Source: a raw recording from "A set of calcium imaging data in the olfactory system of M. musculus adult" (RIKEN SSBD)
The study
In vivo two-photon GCaMP imaging of sensory neurons, their axon terminals in olfactory bulb glomeruli, and mitral/tufted cells. The collection was made to compare activity during nasal airflow (natural breathing, artificial sniffing or continuous flow) and during odors at several dilutions.

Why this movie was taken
It is one full-field trial of many, in a living, tracheotomized mouse, with GCaMP3 in mitral/tufted cells (dendrites in glomeruli, inferred). The odor is cineol 1:100 (dilution inferred from the file name), with artificial sniffing at one cycle per 0.6 s (inferred). Both panels show the same 509 x 509 µm field, 1.99 µm per pixel. Left: fluorescence in gray. Right: dF/F against the mean of 48-53 s; black no change, red +30%, yellow +80%, white +150% or more, blue -25%, cyan -50%. There are 88 frames, 0.429 s apart, from 39.9 to 77.3 s of an 81 s recording. Stimulus times were not recorded; onset near 55 s is inferred from other trials, and the end of the odor is unknown. Limits: 3-frame running mean, spatial blur, no offset subtraction, no motion or bleaching correction; too slow to resolve sniffs, so flicker or banding may be aliasing. The trial was not chosen for its content and may be uneventful.

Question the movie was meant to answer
Does fluorescence in this field change around the inferred odor time, and if so where, when and in which direction?

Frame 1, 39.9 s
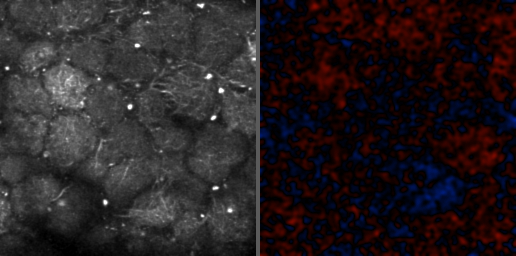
The mitral and tufted cells of the olfactory bulb are near rest, about 15 s before the inferred odor onset. Their dendrites probably supply most of the GCaMP3 signal here: fine processes branch inside rounded glomeruli, packed side by side and separated by darker borders where periglomerular and glial cell bodies normally sit. In the mouse, sensory axons carrying the same odorant receptor converge on one or a few glomeruli per bulb half and release glutamate onto these tufts. Calcium then enters through glutamate receptors and voltage-gated channels, while local interneurons can inhibit both axon terminals and tufts. Airflow alone can also drive some inputs, so artificial sniffing may sustain ongoing activity. Cineol will test which glomeruli are excited, suppressed or left unchanged.

Resting brightness differs among glomeruli, which could reflect GCaMP3 expression, depth or tonic calcium, so it does not rank their activity. Relative to the 48-53 s reference, most tissue shows only weak, mottled deviations. One glomerulus-sized patch is modestly lower, while a large neighboring glomerulus is slightly higher. Because the reference comes later, the lower patch means calcium there may rise before the odor, perhaps through spontaneous or sniff-driven activity; slow drift or aliasing of the sniff rhythm could give the same pattern.

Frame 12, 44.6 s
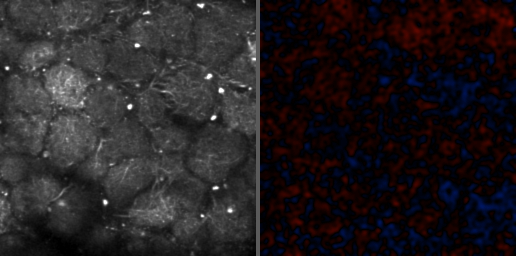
The mitral and tufted cell tufts keep fluctuating weakly around rest, with no sustained response, as expected about 10 s before the inferred odor onset. The glomerulus crossed by coarse dendrites rises modestly from about 41.6 s, stays up through 42.9 s, then falls to slightly below reference by 44.6 s. The brightest resting glomerulus is raised earlier, around 40.8-41.6 s. All these changes stay well under 30%.

Because these rises fill single glomeruli at different times, they fit local shared input better than a whole-field brightness change. Sister mitral and tufted cells share one glomerulus's sensory axons, and in other work gap junctions and glutamate spillover help synchronize their tufts. Spontaneous or airflow-driven input, cut short by local inhibition, is probable, but aliased sniffing could also contribute.

The low patch noted earlier had largely returned to reference by 40.8 s, so a brief fluctuation now looks likelier than slow drift. A cineol response must outlast or exceed this background.

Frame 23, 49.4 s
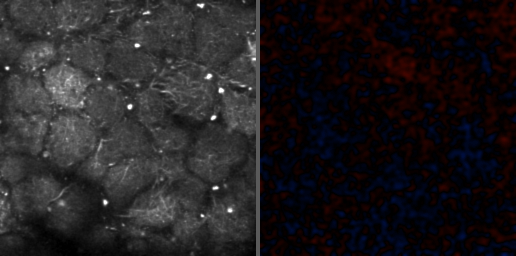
The mitral and tufted tufts keep producing brief calcium fluctuations, one or two glomeruli at a time, about 6 s before the inferred odor onset. A large, dim glomerulus is up by 45.1 s, and a nearby one filled with fanning dendrites joins it at 45.5 s; both reach only about 6-8%. The fanning one is back near reference by 46.3 s, while the dim one stays raised through 47.2 s, fades at 47.6 s and is slightly below reference now. The brightest resting glomerulus rises by about 7% at 48.1 s. The glomerulus crossed by coarse dendrites, low at 47.6 s, rises by a similar amount at 48.5 s and falls again.

Neighbors that rise almost together but end separately suggest that each glomerulus's own sensory drive and inhibition set the duration. Aliased sniffing should recur about every 1.5 s, so the dim glomerulus's single rise fits a burst of spontaneous or airflow-driven input better, though this is not proven. No rise is sustained. The present flatness is partly built in, because this moment lies inside the reference window.

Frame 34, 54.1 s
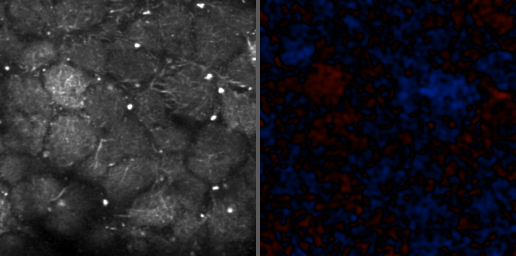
The mitral and tufted tufts are still fluctuating glomerulus by glomerulus just before the inferred odor onset, and some of these swings now go below reference. A dim glomerulus beside the coarse-dendrite one is raised by about 5% at 49.4-50.2 s, then about 7% low at 51.9-52.4 s, and recovers by 54.1 s. The brightest resting glomerulus does the reverse, low at 50.2 s and modestly raised now. The fanning glomerulus rises briefly at 51.5-51.9 s, and a small glomerulus beside the brightest one dips from about 53 s.

Now the coarse-dendrite glomerulus is about 7% low across its whole tuft. Fewer airflow-driven or spontaneous bursts, or stronger periglomerular inhibition, could lower its calcium. It made shallower dips of 2-4% at 44.6 and 47.2-47.6 s, so this is not yet evidence of odor suppression. Dips within the reference window may also simply be the quiet phases of an active glomerulus measured against its own average.

The opposite timing argues against a shared brightness change, though it does not show that glomeruli inhibit one another. No sustained response has begun.

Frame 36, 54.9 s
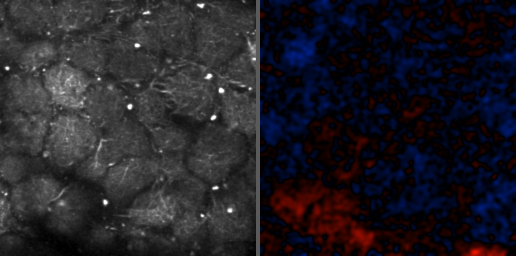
A group of mitral and tufted tufts now increases its calcium together, close to the inferred odor onset. Two adjacent dim glomeruli, beside the short curved dendrite, are near reference at 54.5 s and about 7% up across most of their area at 54.9 s, with the dendrite itself up about as much. The rise reaches about 16% in a patch toward the fanning glomerulus, and up to about 25% in another at the field's edge farther along. A narrow strip between the two dim glomeruli stays near reference, which fits calcium entry within the tufts.

In the dim glomeruli this is no larger than the earlier background bursts, which reached about 10%, but it spans several neighbors at once. It is probably the start of cineol-driven glutamate release from sensory axons, although one frame cannot exclude a strong sniff-driven burst. The tufts that rise first lie in the part of the field scanned last in each frame, so they may be caught later after a shared onset rather than respond sooner. Temporal averaging also blurs the true start and size.

The coarse-dendrite glomerulus has mostly recovered, so its dip was transient. A small glomerulus beside the brightest one remains about 9% low, but its dip began before this rise, so odor suppression is unproven.

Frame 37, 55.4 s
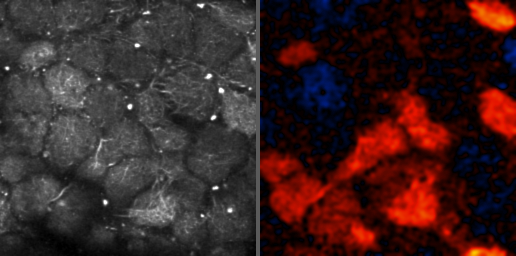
The mitral and tufted cells have switched from isolated bursts to a strong, patterned response, so cineol-driven input from sensory axons is now the likeliest cause. Calcium fills many tufts at once: glomeruli at the far side of the field, the fanning glomerulus, a small cluster beside the coarse-dendrite one and the glomerulus next to it rise by about 20-40%, with the corner glomerulus among the highest. Most were near reference at 54.9 s. The two dim glomeruli now reach only about 13-20%, so their head start was small and probably reflects when the onset fell within the scan. The curved dendrite between them climbs to about 26%, above both tufts, so calcium probably enters its shaft as well.

Sharp borders and unresponsive neighbors, including the coarse-dendrite glomerulus, fit receptor-specific input and argue against a shared brightness change.

The small glomerulus beside the brightest one reverses from low to raised, so its dip was not odor suppression. The brightest glomerulus is now modestly low, by about 6%; interglomerular inhibition is possible, but similar dips preceded the odor.

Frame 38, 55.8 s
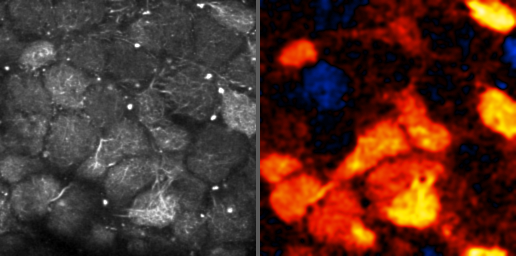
The cineol-like response is still building: mitral and tufted tufts that were already active gain calcium rapidly, and weakly active neighbors join them. The fanning glomerulus climbs from about 33% to nearly 80% above reference, and the corner glomerulus and those at the far edge reach similar levels. The two dim glomeruli lag well behind, at about 42% and 28%. Differences in receptor affinity, sensory drive and local inhibition could explain this spread, although GCaMP3 kinetics and frame averaging shape the apparent rise.

The large glomerulus beside the fanning one was barely raised and now exceeds 30% across most of its area. Fanning dendrites are conspicuously raised where they leave the tuft, consistent with calcium entry along shafts, probably through voltage-gated channels.

The coarse-dendrite glomerulus still barely responds. The brightest resting glomerulus stays low, now about 9% and with a clearer border, and a patch between the corner and far-edge glomeruli is about 15% low. Loss of calcium that deepens while neighbors are excited strengthens the case for local inhibition or lost tonic drive. Its persistence will be the test.

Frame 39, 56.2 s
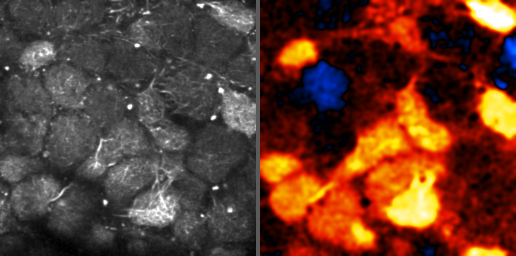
The mitral and tufted cells are still gaining calcium in nearly every tuft already recruited, so cineol-like drive has not yet reached a plateau. The fanning glomerulus passes 100% above reference, the far-edge glomerulus climbs to about 100%, and the corner one approaches the 150% display limit. The small cluster beside the coarse-dendrite glomerulus roughly reaches 60-75%, and a weaker branching patch toward the corner glomerulus now exceeds 30%.

Calcium also rises along processes: the cluster tapers into an active dendrite at its exit, and the curved dendrite, at about 75%, outshines the two dim tufts beside it. Spikes backing up into these shafts could open voltage-gated channels, while unlabelled axons probably dilute the tuft signal.

The brightest resting glomerulus deepens to about 14% low and is almost uniformly so, while the patch between the corner and far-edge glomeruli reaches about 26% low. Movement is far too small to cause either, and both dips recur in two repeat trials. Interglomerular inhibition through periglomerular or short-axon cells could do this, but so could lost sensory drive: in other mice, suppressed mitral/tufted calcium was nearly always matched by a fall in glutamate input (PMC8059884).

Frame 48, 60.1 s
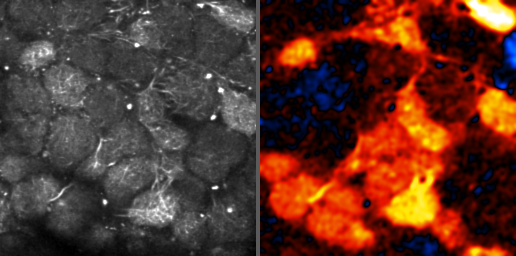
The mitral and tufted cells pass from build-up into uneven decline. The fanning and far-edge glomeruli peak at 56-57.5 s, above 100%, then ease to roughly 85% and 65%. The two dim glomeruli fade to about 43% and 33%, while the curved dendrite between them stays near 75%. Receptor adaptation and presynaptic inhibition of sensory axons probably weaken the drive; in other mice, habituation of glomerular responses to a 30 s odor arose mostly in the nose (PMC4585128). Odor offset alone fits less well, because the corner glomerulus stays above 130% and the branching cluster near it keeps gaining calcium to about 60%.

Weaker inputs also appear: a small tuft beside the fanning one rises late, peaks near 70% at 57.5-58.0 s and falls back to about 40%. The coarse-dendrite glomerulus rises briefly to about 15%, mostly along single dendrites, so some of its cells may receive cineol-related input.

The brightest glomerulus recovers from about 14% low to 5-6% low while its neighbors remain active, so its dip is partly transient. The patch between the corner and far-edge glomeruli instead holds near 28-30% low, as long as its neighbors stay excited. Inhibition or reduced sensory drive could both produce this.

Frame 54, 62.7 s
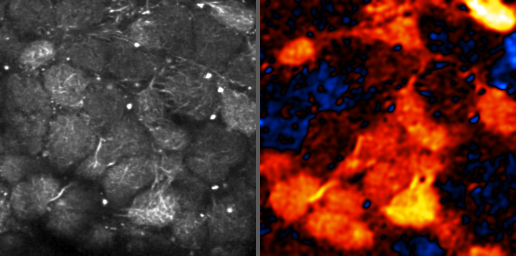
The mitral and tufted cells are now in a slow decline that proceeds at a different rate in each glomerulus. The far-edge glomerulus falls steadily from about 63% to 38% above reference. The cluster beside the coarse-dendrite glomerulus drops less, and the branching cluster loses its late gain, from about 60% to 40%. In contrast, the fanning glomerulus holds near 85-90% until a dip to about 77% at the end, the corner one eases only from about 135% to 119%, and the two dim glomeruli hold around 35-45%. Receptor adaptation and local feedback inhibition, differing by glomerulus, could explain this spread; the glutamate drive itself also changes differently from glomerulus to glomerulus in other mice (PMC8059884). Odor offset remains possible if some tufts keep firing or clear calcium slowly.

The dendrite shaft between the dim tufts stays above them, near 75%, consistent with continuing spikes or slow calcium clearance.

The brightest glomerulus remains modestly low, and its dim edge-side neighbor sinks below reference from about 61.0 s. A dark patch at the field's edge beside the fanning glomerulus is also about 12% low, having sunk since the response began. Inhibition may be spreading, but several unresponsive glomeruli also drift down slightly, so bleaching or a blood-flow change could contribute.

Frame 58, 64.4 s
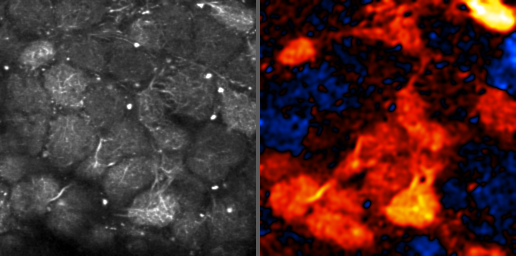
The mitral and tufted cells keep losing calcium slowly, and the fanning glomerulus now joins the decline. It holds near 75-80% through about 63.5 s, then eases to roughly 65%, with its exiting dendrites remaining active. The far-edge glomerulus slips to about 25%, and the clusters beside the coarse-dendrite glomerulus and near the corner weaken too. No abrupt, shared collapse marks odor offset; adaptation and feedback inhibition remain probable, though slow clearance after offset could look similar.

Meanwhile, poorly responding tissue beside the fanning glomerulus slips from near reference to only about 3% below it, within its pre-odor range. The clearer losses lie elsewhere: the edge-side neighbor of the brightest glomerulus deepens to about 8%, the brightest one stays about 6% low, a dark patch beside the fanning glomerulus is 14% low, and the patch between the corner and far-edge glomeruli is still 25% low. Lateral inhibition through short-axon or periglomerular cells could remove their tonic activity, as could weaker sensory drive. Bleaching or activity-evoked blood flow could also lower fluorescence, but not by such different amounts side by side. The coarse-dendrite glomerulus stays slightly above reference.

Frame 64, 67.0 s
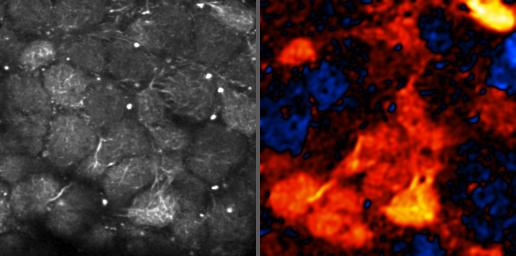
The mitral and tufted tufts now mostly hold their calcium, with slow losses in a few glomeruli, so the drive has settled to a weaker, fairly steady level. The fanning glomerulus recovers briefly to about 73% at 65.3 s and then stays near 65%, and the two dim tufts stay around 30-40% with their curved dendrite still higher, near 65-75%. The far-edge glomerulus wavers between about 20% and 30% and ends at about 17%, a step hardly larger than its earlier wavering. The cluster beside the coarse-dendrite glomerulus stays near 30%, and the corner one has eased to about 100%, well below its peak. A brief gain shared by several tufts at 65.3 s could be sniff-linked or aliased; nothing here yet resembles a field-wide odor offset.

The poorly responding tissue beside the fanning glomerulus wavers within a few percent of reference. The brightest resting glomerulus and its edge-side neighbor remain 7-9% low, a patch beside the branching cluster is about 5% low, and the patch between the corner and far-edge glomeruli is still over 20% low. Lateral inhibition or reduced tonic drive could hold them there; bleaching alone would not pick out these places.

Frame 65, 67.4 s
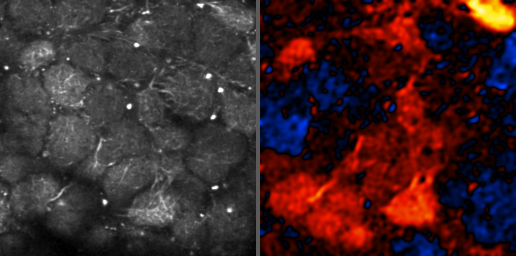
The mitral and tufted cells now lose calcium in many tufts at once, the first broadly shared drop since the response began. The fanning glomerulus, steady near 65%, falls to about 40% in one frame, and its exiting dendrites fall with it. The large glomerulus beside it and the two glomeruli between it and the coarse-dendrite one roughly halve, the far-edge glomerulus reaches reference, and the two dim tufts ease to about 25%. The curved dendrite, near 45%, still stands clearly above them.

Synchrony across glomeruli with different time courses fits a common loss of sensory drive, so odor offset is now plausible. A deep sniff-linked trough remains possible until the fall persists. The corner glomerulus dims only from about 100% to 86%, and the branching cluster near it hardly changes; their input or calcium may clear more slowly.

Poorly responding tissue beside the fanning glomerulus sinks slightly, but the brightest resting glomerulus does not deepen, which argues against a uniform brightness loss.

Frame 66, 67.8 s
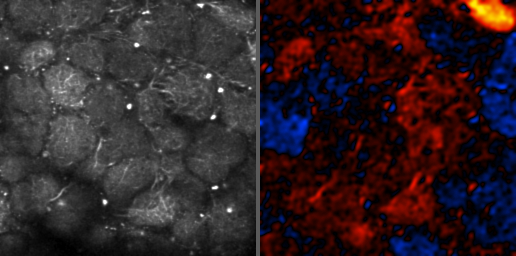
The mitral and tufted cells go on losing calcium together, so the sharp drop at 67.4 s was not one sniff-linked trough, and loss of cineol drive is now the likeliest explanation. The fanning glomerulus falls again, from about 40% to roughly 15% above reference, the two dim tufts to about 8%, and the large glomerulus beside the fanning one almost to reference. Two consecutive large losses contrast with the slow decline before and fit calcium clearance plus GCaMP3 decay after sensory axons stop releasing glutamate. The curved and exiting dendrites fall too but still stand out along their shafts.

The far-edge glomerulus overshoots to about 9% below reference; inhibition outlasting the input is possible, or loss of its tonic drive. The patch beside it moves the opposite way, recovering from over 20% low to about 11% low, so its deficit lifts as the excitation ends, as expected if excited neighbors inhibited it. The coarse-dendrite glomerulus rises to about 9%, and does so again at offset in two repeat trials, so release from inhibition is likelier than a chance burst and the loss is not a field-wide dimming. The corner glomerulus dims but remains strongly raised, near 60%. The edge-side neighbor of the brightest glomerulus stays about 10% low, without rebound.

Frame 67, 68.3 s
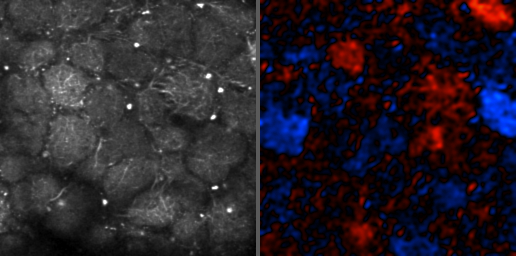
The mitral and tufted cells have largely returned to rest wherever cineol-like drive was broad, which strengthens the case for odor offset. The fanning glomerulus falls from about 15% to reference, its exiting dendrites keep only a faint trace, and the two dim tufts and their curved dendrite are almost indistinguishable from background. The corner glomerulus drops steeply too, from about 60% to under 30%, so its prolonged response probably depended on continuing sensory input rather than slow clearance alone. Part of the cluster beside the coarse-dendrite glomerulus outlasts its neighbors at about 12%, and the coarse-dendrite tuft stays about 11% up along its strands.

The far-edge glomerulus sinks to about 20% below reference across its whole tuft, fitting inhibition that outlasts the input or a pause in tonic drive; sideways movement is below 1 µm, too little to produce it. The edge-side neighbor of the brightest glomerulus stays about 12% low.

Local activity also appears: a small glomerulus beside the brightest one, silent during the odor, rises to about 15% across its tuft, while its small neighbor, strongly excited before, falls about 10% below reference. Both changes recur at this moment in two repeat trials, so an offset response, perhaps released inhibition, explains the rise better than an ordinary airflow-driven burst.

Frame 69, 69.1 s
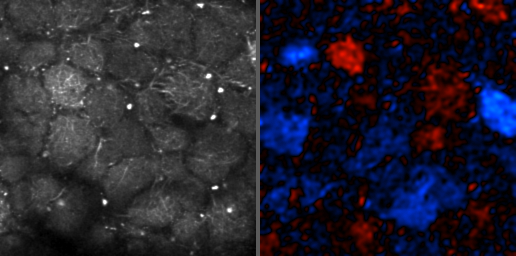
Several strongly driven mitral and tufted tufts now overshoot rest, with calcium falling below its pre-odor level. The fanning glomerulus, near reference at 68.3 s, sinks steadily to about 16% below it, and its exiting dendrites cross below too. Loss in both tuft and shaft suggests that these cells fire less than before the odor. Adapted sensory axons may no longer relay airflow, or local inhibition may outlast the drive. The far-edge glomerulus reaches about 26% low. Tissue shift is a poor explanation, because movement stays under 1 µm and the same undershoots follow cineol in two repeat trials.

The corner glomerulus keeps losing calcium, to about 10-15% above reference, and the cluster beside the coarse-dendrite glomerulus fades. The coarse-dendrite tuft stays slightly raised, and the two small glomeruli diverge: the one silent during the odor is about 22% up, while its neighbor, an odor responder, falls about 24% down, so bleaching alone cannot explain the pattern. In other mice, mitral/tufted glomerular activity after odor offset was likewise anticorrelated with activity during the odor, perhaps through release of odor-evoked inhibition (PMC13066794).

The brightest resting glomerulus is back near reference, while its dim edge-side neighbor stays about 13% low, so these two deficits have separate time courses.

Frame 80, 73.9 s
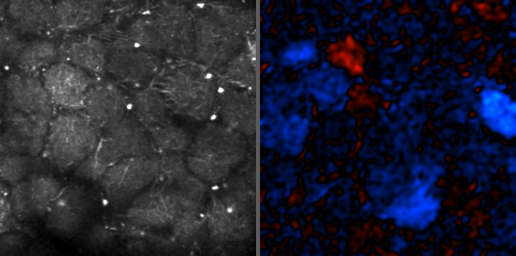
The mitral and tufted cells settle into a lasting post-odor state rather than simply returning to rest. The far-edge glomerulus stays about 26% below reference and the fanning one deepens to about 20% low over some 5 s, too long for GCaMP3 decay alone. The small former responder near the brightest glomerulus stays about 20% low as well. Reduced tonic firing is probable, through adapted sensory axons that relay less airflow drive or through persistent local inhibition. The fanning deficit holds in its tuft, and the large glomerulus beside it stays some 7% low, while the glomerulus next to the cluster drifts back to reference, so recovery is glomerulus-specific.

Residual excitation dies away: the coarse-dendrite tuft nears reference by about 70-71 s, and the neighboring cluster fades with small wavering until nearly gone now. The corner glomerulus retains a weaker patch.

The small raised glomerulus near the brightest one holds at about 15%, far longer than the pre-odor bursts. Disinhibition fits, because it begins when the odor response collapses, although direct offset excitation is also possible. The brightest glomerulus sinks to about 10% low from about 70 s, perhaps through inhibition; bleaching is unlikely to be the main cause, since other weakly responding glomeruli stay within a few percent of reference.

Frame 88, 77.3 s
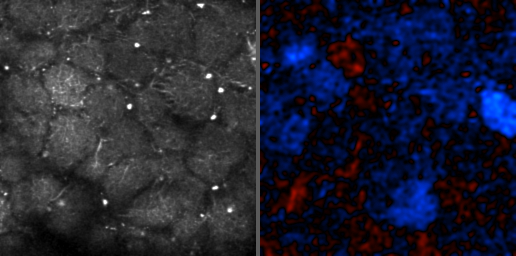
The mitral and tufted cells are drifting slowly toward rest, but about 9 s after the probable odor offset some glomeruli have still not recovered. The fanning glomerulus eases only from about 20% to 16% below reference, whereas the far-edge one stays about 25% low and the small former responder near the brightest glomerulus about 20% low. Tonic drive or local inhibition probably recovers at a different rate in each glomerulus. Bleaching can add only a few percent, and movement under 1 µm cannot empty whole tufts.

The small raised glomerulus near the brightest one weakens to about 7%, so its late excitation or disinhibition is fading. The corner glomerulus loses its residual patch. The brightest glomerulus stays 10-14% low. The coarse-dendrite tuft dips to about 9%, slightly beyond its pre-odor dips. Narrow rises along a bright shaft fit slight movement as well as dendritic calcium.

Overall, this field responds from about 54.9 s with strong, glomerulus-specific excitation, declines sharply from 67.4 s and leaves lasting local undershoots. Two repeat cineol trials show the same places, directions and times, so the response is locked to the stimulus, but without a blank trial cineol itself cannot be separated from other effects of odor delivery.

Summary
Sensory axons sharing one odorant receptor converge on a glomerulus and excite its mitral and tufted tufts, while periglomerular and short-axon interneurons restrain both. GCaMP3 reports the resulting calcium. From 39.9 to about 54.5 s, tufts showed only brief fluctuations of about 10% or less, one or two glomeruli at a time, probably spontaneous or airflow-driven. At 54.9 s a first weak rise appeared, and by 55.4-56.2 s many tufts and exiting dendrites had joined. The fanning and far-edge glomeruli peaked above 100% at 56-57.5 s, then declined at different rates, as adaptation and feedback inhibition would predict. The corner glomerulus fell more slowly, from about 145% to 100% by 67 s. As excitation rose, the brightest resting glomerulus sank by up to 14% and a patch between the corner and far-edge glomeruli by about 30%, through inhibition or reduced sensory drive. From 67.4 to 68.3 s calcium dropped in most active tufts, consistent with loss of odor drive, and the low patch recovered. The fanning and far-edge glomeruli then sank about 20% and 25% below their pre-odor level and were still low at 77.3 s.

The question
Yes: fluorescence changes close to the inferred odor time, mainly upward and confined to particular glomeruli and their dendrites. The frame at 54.9 s shows the start, 62.7 s the sustained pattern with unresponsive or low neighbors, 67.8 s the shared fall, and 77.3 s the lasting undershoots. The movie answers where, when and in which direction clearly for the strong increases, which far exceed the background at 39.9 s. The larger decreases are also credible: movement stays below 1 µm, weakly responding glomeruli drift by only a few percent, and two repeat cineol trials show the same decreases in the same places. The mechanism of the decreases stays open, and blood flow could still contribute. The repeats show that the response is locked to the stimulus, but stimulus times were not recorded and there is no blank trial, so cineol itself is not proven as the cause.

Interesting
1. Undershoot does not simply follow response size. The fanning, far-edge and a small glomerulus beside the brightest one end about 15-25% low, but the corner glomerulus, the strongest responder, ends near reference. Both repeats agree. Adaptation or inhibition may be glomerulus-specific. Confidence is high for the pattern and low for the mechanism; test with axon-terminal or glutamate imaging and GABA-B block.

2. A small glomerulus with almost no response during the odor rises to about 22% after 68 s and is still about 7% up at 77.3 s, beside a responder that is now low. It does so in both repeats. In other mice, activity after odor offset is anticorrelated with activity during the odor, perhaps through release of inhibition (PMC13066794). Confidence is high for an offset-locked rise and moderate for disinhibition; test with varied odor duration, blank trials and short-axon cell silencing.

3. The curved dendrite between the two dim glomeruli rises to nearly 80%, against about 55% and 40% in the tufts beside it, and both repeats show this. Spikes may load the shaft, although unlabelled axons dilute tuft signal. The slight lead of these glomeruli at onset instead follows the order in which the field is scanned, so it does not show a shorter latency. Confidence is high for the shaft difference and low for its cause; test with fast line scans and sparse labelling.

